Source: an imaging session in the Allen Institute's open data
# One picture in eight rebalances inhibition in the visual cortex of a learning mouse

A mouse that was still learning a visual task watched eight photographs for an hour, while 444 inhibitory neurons were recorded in its primary visual cortex. One photograph, number 62 in the Allen set, stood apart. When it began to flash, nearly a third of the inhibitory cells climbed to a plateau and stayed there, even through the grey gaps between flashes. A tenth of the cells sank.

Picture 62 did not achieve this by being a strong stimulus. It evoked the smallest flash response of the eight, and when the flashes ended at the close of the session, most of the same cells rose and sank. One reading is that ordinary pictures hold down a large, superficial set of inhibitory cells, and that this picture lets them go.

## The circuit and the experiment

Cortical inhibitory neurons inhibit one another as well as excitatory cells. Parvalbumin (PV) cells act on cell bodies, somatostatin (SST) cells act on dendrites, and VIP cells mainly inhibit SST cells, which inhibit them in return. Earlier work with gratings found that high contrast favours SST cells and suppresses VIP cells, while low contrast does the reverse (Millman et al., 2020, PMC7591255).

In this four-month-old female, inhibitory neurons of all classes carried the calcium indicator jGCaMP8s. The classes cannot be told apart here, so every assignment to a class below is a guess. Eight planes, each 400 µm wide, were imaged 10.7 times a second at depths of 36 to 324 µm, from layer 1 to about the top of layer 4. Activity is given as percentage change in fluorescence (ΔF/F), or in units of each cell's own standard deviation (SD).

A picture flashed for 0.25 s every 0.75 s. After a run of repeats, typically 13, another picture took over, and a lick within 0.75 s of that change earned water. This is the first training stage that uses natural pictures, and the mouse was far from expert. It caught 79 of 279 changes (28%), while licking at 6% of comparable repeats. It ran for 83% of the hour, typically at about 30 cm/s.

## One picture lifts a third of the cells

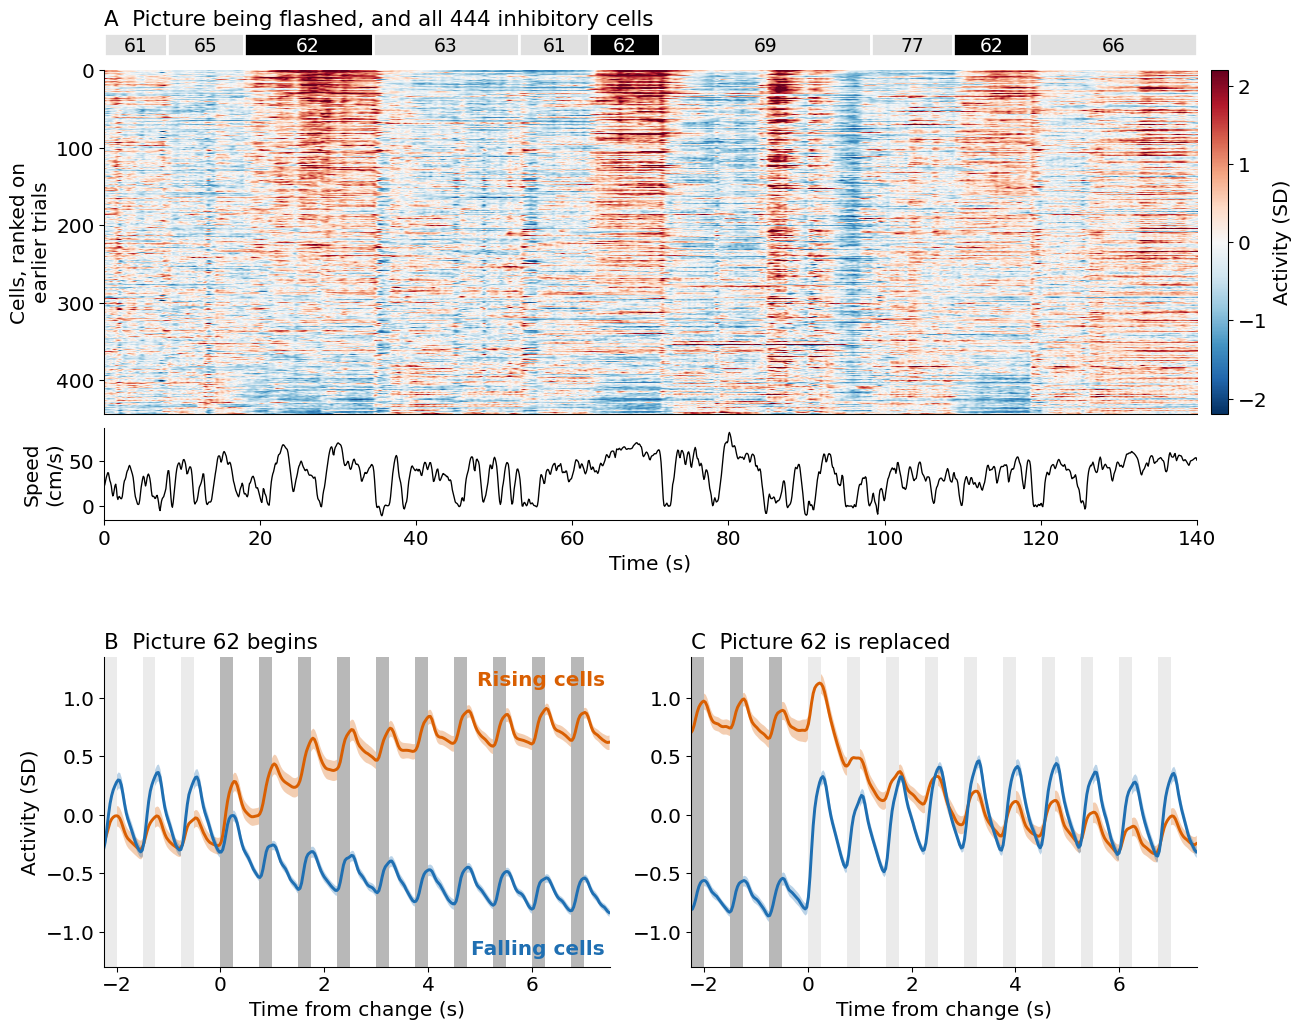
Panel A shows 140 seconds of the whole population. During runs of picture 62, 136 cells (31%) stood at least half an SD above their level during the other pictures, after allowing for running, reward and time in the session. I call them rising cells. Another 45 (10%), the falling cells, stood at least half an SD lower. The median shifts were +21% and −22% ΔF/F. The two groups are the ends of a continuum, with no gap between them and the remaining cells.

No other picture lifted so many cells. The runner-up lifted 72 and the rest between 18 and 41. The falling group was less exceptional in size, since other pictures lowered between 12 and 76 cells. When the picture labels were shifted in time, at most one cell qualified for either group.

The preference was stable. Each cell's shift in the first half hour predicted its shift in the second (r = 0.86). The difference between the two groups, chosen in one half, picked out the runs of picture 62 in the other half almost without error. Rising cells occasionally surged during other pictures too, but then the falling cells tended to rise with them.

The mouse ran fast during picture 62, and running is known to excite PV, SST and VIP cells during visual stimulation (Pakan et al., 2016, PMC5030095). Yet at matched speeds the rising cells were still about 0.9 SD higher, and in six brief spells of standing still they were 0.6 SD higher. Stray light from the surrounding fibres cannot explain the shift either. Raw fluorescence rose 11% in the rising cells and 3% around them, and it fell 8% in the falling cells while their surroundings brightened slightly.

## The rise looks like release from inhibition

Panels B and C above follow the two groups through unrewarded changes, with picture 62 in dark stripes. The falling cells registered the picture first. On changes that the mouse ran through, their response departed from the usual one within 0.1 s, whereas that of the rising cells departed at about 0.2 s. The rising cells then climbed in steps. They were halfway up by the second flash and near their plateau by the sixth, about 4 s after the change.

The return was lopsided. One flash of another picture restored about 80% of the falling cells' lost activity. The rising cells gave a last brief response, lost half their elevation by the second flash, and shed the rest over some 4 s more. Slow clearance of calcium probably contributes to these tails, so firing may switch faster than fluorescence does.

Once the plateau was reached, each flash of picture 62 added no more to the rising cells than other pictures did: 5.0% ΔF/F against 5.8%. What had changed was the floor from which they responded. In the falling cells, by contrast, the flash response itself shrank from 13.4% to 5.2%. A weak overall response was not enough: picture 69 was nearly as weak, but it still drove the falling cells and produced no plateau.

My guess is that each flash gives the rising cells brief excitation followed by inhibition, and that picture 62 fails to recruit the inhibition. Rising cells would then be rich in VIP cells and falling cells in SST cells, as in the low-contrast regime found with gratings. Picture 62 may simply offer little contrast to this patch of cortex. The pictures were not available for inspection, so this could not be checked.

Two results argue against a simple seesaw. With picture and running accounted for, the two groups fluctuated together from flash to flash (r of about +0.4), rather than in opposition. They were also not opposed across the other seven pictures. Shared input could be masking mutual inhibition, but the groups could equally inherit their different preferences from excitatory cells.

## Most of the same cells rise when the flashes end

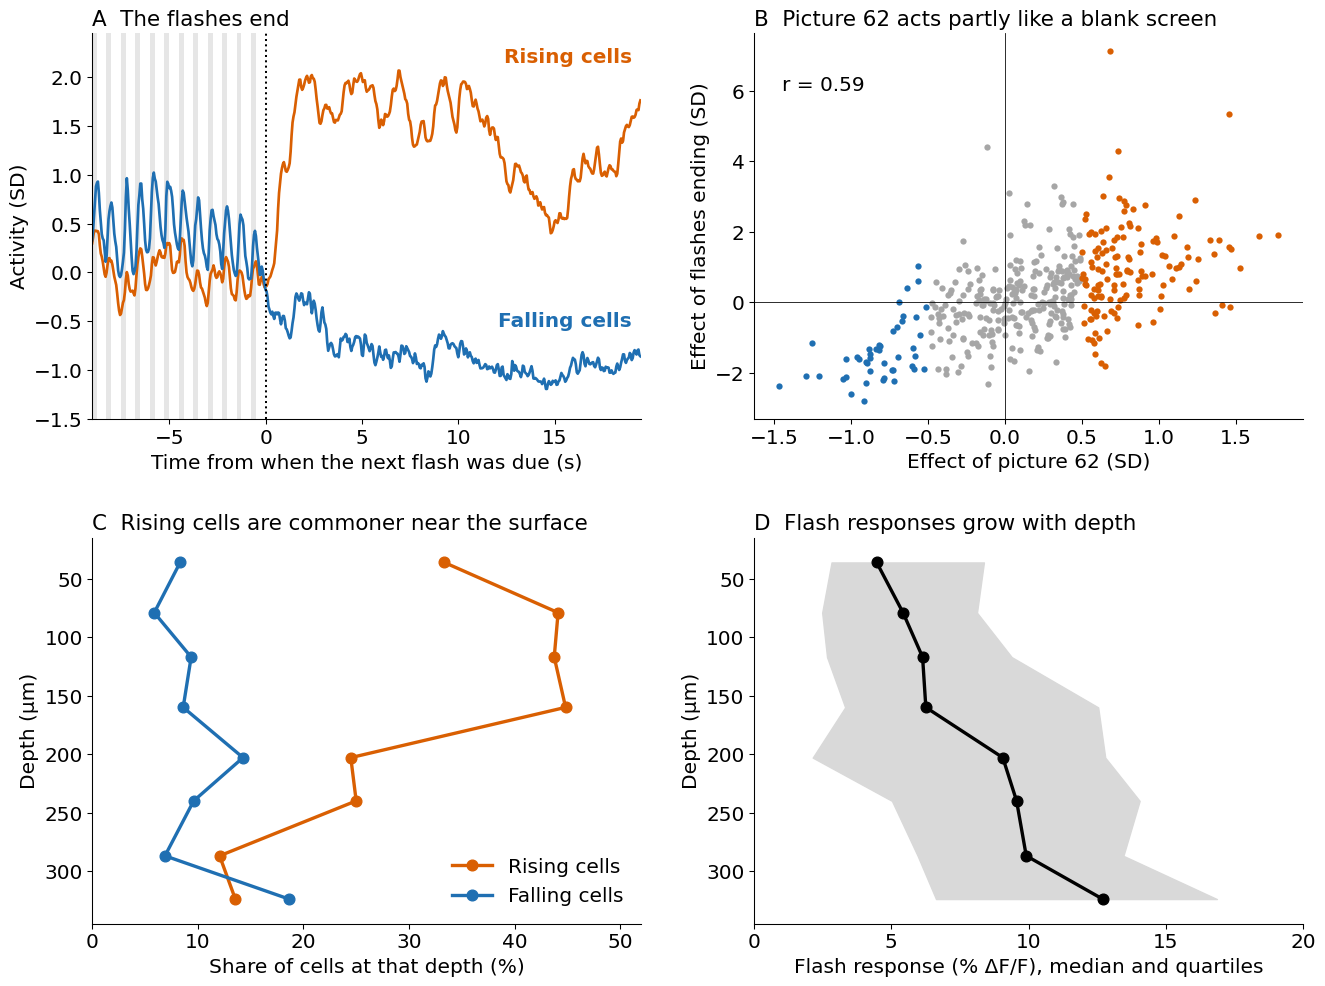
If picture 62 acts by failing to drive the circuit, then showing no picture should have a similar effect. Imaging continued for 20 s after the last flash, presumably with a grey screen, and this period played no part in choosing the groups. About half a second after the next flash was due, the rising cells began to climb, and within 2 s they had gained about 2 SD (panel A). The falling cells sank.

Compared with running during the preceding two minutes, 108 of the 136 rising cells were higher and 41 of the 45 falling cells were lower, while the remaining cells split about evenly. Speed was nearly the same, 53 against 51 cm/s. Across all cells, the effect of ending the flashes correlated with the effect of picture 62 at r = 0.59 (panel B). For each of the other seven pictures the correlation was slightly negative. None of 140 equally long stretches of those pictures matched picture 62 as well; the best reached 0.44.

This was a single event, and surprise may have added to it. The 20 s before the first flash gave weaker support (r = 0.31). The falling cells were again low, 38 of 45, but only 76 of the rising cells were high. So the falling cells seem plainly to need visual drive. The rising cells may need both its absence and something else, such as arousal or the interruption of an expected sequence.

In well-trained mice, VIP cells ramp up when a familiar picture is omitted. They are suppressed by familiar pictures and driven by novel ones (Garrett et al., 2020, PMC7043888). The rising cells here combine features of both conditions: 122 of the 136 were excited by the average flash, yet most were more active once the flashes ended. This could be an intermediate stage of learning, although one session cannot show a progression.

## Plateaus favour upper cells, flashes deeper ones

The average repeated flash excited 401 of the 444 cells (90%) and suppressed only 19 (4%); subtracting all the surrounding fluorescence gives 83% and 11%. At least half of all cells were excited by every one of the eight pictures. Suppression was more often specific to a picture, with 60 cells suppressed by at least one, and most of these excited by another. The population signal began to rise within about 50 ms of picture onset. Only 10 cells peaked 0.4 s or more after onset, well into the grey gap, so responses to the end of a single flash were rare.

Depth mattered in two opposite ways (panels C and D above). Rising cells made up 33% of cells in the most superficial plane, 44% at 79–160 µm, and 13% at 287–324 µm. The median flash response went the other way, from 5.3% ΔF/F in the top three planes to 10.9% in the bottom two. Falling cells occurred at all depths and were strong followers of flashes, with a median response of 14% against 6% in the rising cells.

The difference in flash response held during steady running and widened during stillness. It also held among the brightest cells after all the surrounding fluorescence was subtracted. Upper and lower planes were probably imaged with different beams, which may sharpen the step between 160 and 203 µm.

The gradient fits known anatomy. VIP cells are concentrated in upper layer 2/3, while PV cells become more common towards layer 4, where thalamic input arrives. Layer 1 mostly holds a fourth class, LAMP5 cells, so the rising cells are unlikely all to be VIP cells. On this reading, deeper inhibition mainly tracks each arrival of visual input, while much of the upper inhibition also reflects which picture has been showing over the last few seconds.

## The cells signal changes that the mouse ignores

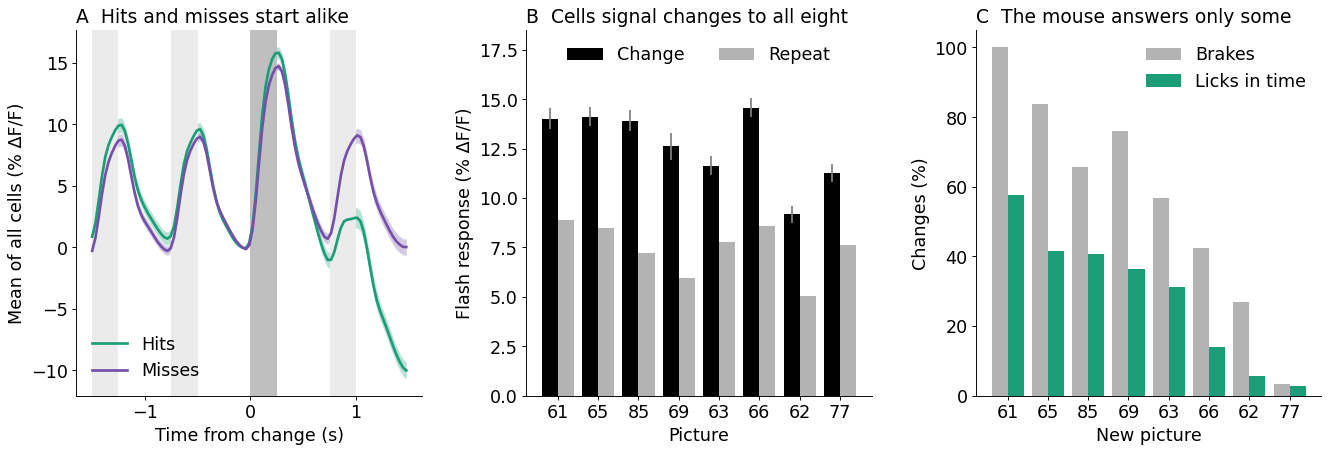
The first flash of a new picture evoked 1.7 times the response to a repeat, 12.7% against 7.3% ΔF/F, or 1.4 times when the mouse ran straight through. It was reliably larger in 339 cells and smaller in fewer than 20. By the second flash the excess was essentially gone, even when the mouse kept running. Adaptation of the excitatory inputs tuned to the old picture would produce this, without any dedicated change detector.

The mouse answered changes very unevenly (panel C). It caught 19 of 33 changes to picture 61, but only 2 of 35 to picture 62 and 1 of 37 to picture 77. The picture being replaced made no detectable difference (p = 0.95). Its feet said more than its tongue. When running, it braked to less than half speed on 95% of hits, 41% of misses and 16% of repeats, and 38 of the 200 misses drew a lick that was only just too late. Even so, it braked for all 28 changes to picture 61 that found it running, and for just 1 of 30 to picture 77.

The inhibitory cells were far more even-handed (panels A and B). Hits evoked 13.6% ΔF/F and misses 12.4%, and the difference shrank to 0.5 ± 0.5% once picture and speed were allowed for. On held-out trials, the first 0.2 s of population activity ranked a missed change above a repeat 93% of the time. For the almost entirely ignored picture 77, it did so 90% of the time. The same brief activity identified the new picture on 86% of hits and 88% of misses. Neither this early pattern nor the pattern just before the change reliably predicted a hit beyond what picture, speed and time in the session already told.

There were hints of a link. Pictures with larger responses tended to be caught more often (r = 0.62 across eight pictures, p = 0.10), and responses were about a tenth larger when the mouse braked. But picture 66 evoked the largest change response and was caught only 14% of the time. Nor is the plateau a general mark of being ignored, since picture 77 produced none. The main limit on performance may lie downstream, in circuits that act on some changes only. The mouse was not simply licking for favourite pictures: repeats of picture 61 drew licks no more often than repeats of picture 77 (4% against 5%).

## Drinking lowers most inhibitory activity

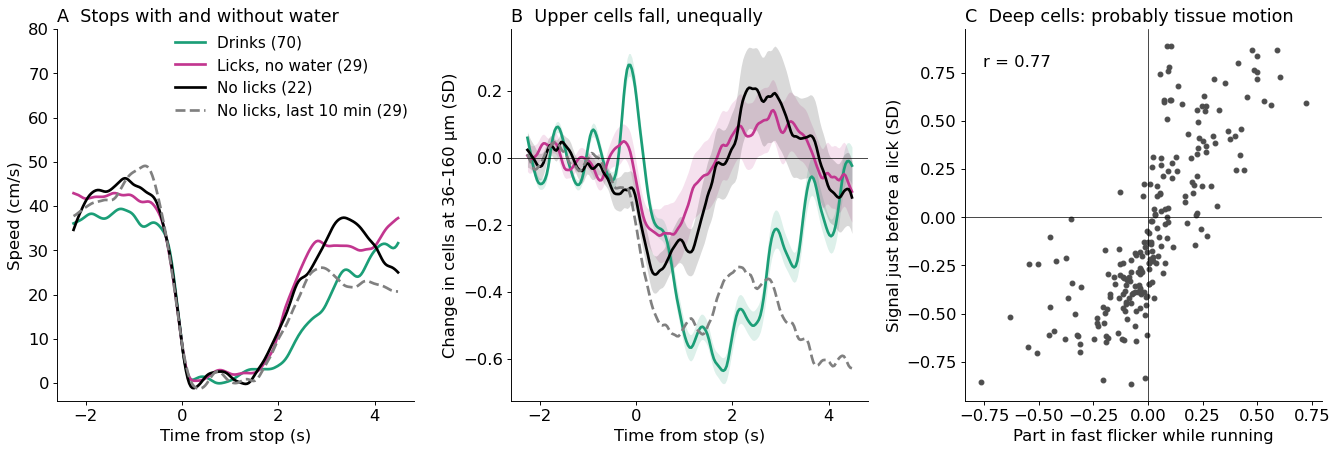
In the two seconds after an earned reward, 159 of the 226 cells in the upper four planes became less active and only 22 became more active. The mean fall was 13% ΔF/F. It was deepest 1.5 s after the water arrived and had half recovered by 2.4 s. Of the 136 rising cells, 103 fell. If they are VIP cells, this contrasts with the cortex-wide excitation by reward reported in an auditory task (Szadai et al., 2022, PMC9683790).

This mouse stopped running to drink, but stopping seems to explain only part of the fall. In the first 50 minutes, stops with water lowered the upper cells by 0.49 SD (panels A and B, solid lines). Stops without water brought only a brief dip, averaging 0.10 SD if the mouse licked and 0.18 SD if it did not, with no reliable difference between the two. Stops with water lasted somewhat longer. Allowing for speed and time left a gap of 0.28 ± 0.07 SD, although it was smaller and uncertain after the first half hour.

The swings widened in the last ten minutes, when the mouse caught only 2 of 43 changes and alternated sprints with complete rest. Stops without licks now lowered the cells by 0.48 SD, from a raised running level (dashed line). At rest, more than 90% of cells were less active than during those sprints, and flash responses were about half their size during steady running.

One guess is that the cells follow arousal, which subsides during drinking or rest but stays high through a brief pause in the task. Such a fall could hide a reward signal. No pupil measurement was available to test it.

## An apparent signal before licks is probably movement

Just before licks made in the absence of a change, 31 cells brightened by more than half an SD and 30 dimmed by as much. The signal began about half a second before the lick, together with braking, and reproduced across separate sets of licks (r = 0.97). All but two of these cells lay below 200 µm. It looked like a deep circuit preparing the action.

It is more likely that the tissue shifted as the mouse braked, carrying some cells into focus and others out. During running, far from any lick, the same cells flickered in opposite directions from one frame to the next. A deep cell's part in that flicker predicted its signal before licks (r = 0.77; panel C above). The two sets of cells also had nearly equal flash responses when the mouse was at rest. Shifts of several micrometres are known to occur in behaving mice (Ryan et al., 2020, PMC7318612).

A real preparatory signal could be buried here, but this session does not establish one. The same pattern also colours individual deep cells' responses to changes and rewards. The effect of picture 62 was unrelated to the flicker (r = −0.05), and removing the flicker left 138 rising and 45 falling cells.

## What this means for the circuit

In this one mouse, inhibitory cells carried a fast signal that marked each flash and each change, largely regardless of whether the animal acted. Beneath it lay a slower balance between cells, set by the current picture and by the animal's state. A single photograph could move that balance for as long as it kept flashing. Averaging over pictures, or measuring each flash only against the moment before it, would hide the rise almost completely.

The proposed mechanism makes two testable predictions. Molecular identification should find VIP cells enriched among the rising cells and SST cells among the falling ones. Lowering the contrast of any of the other seven pictures should make it act like picture 62.

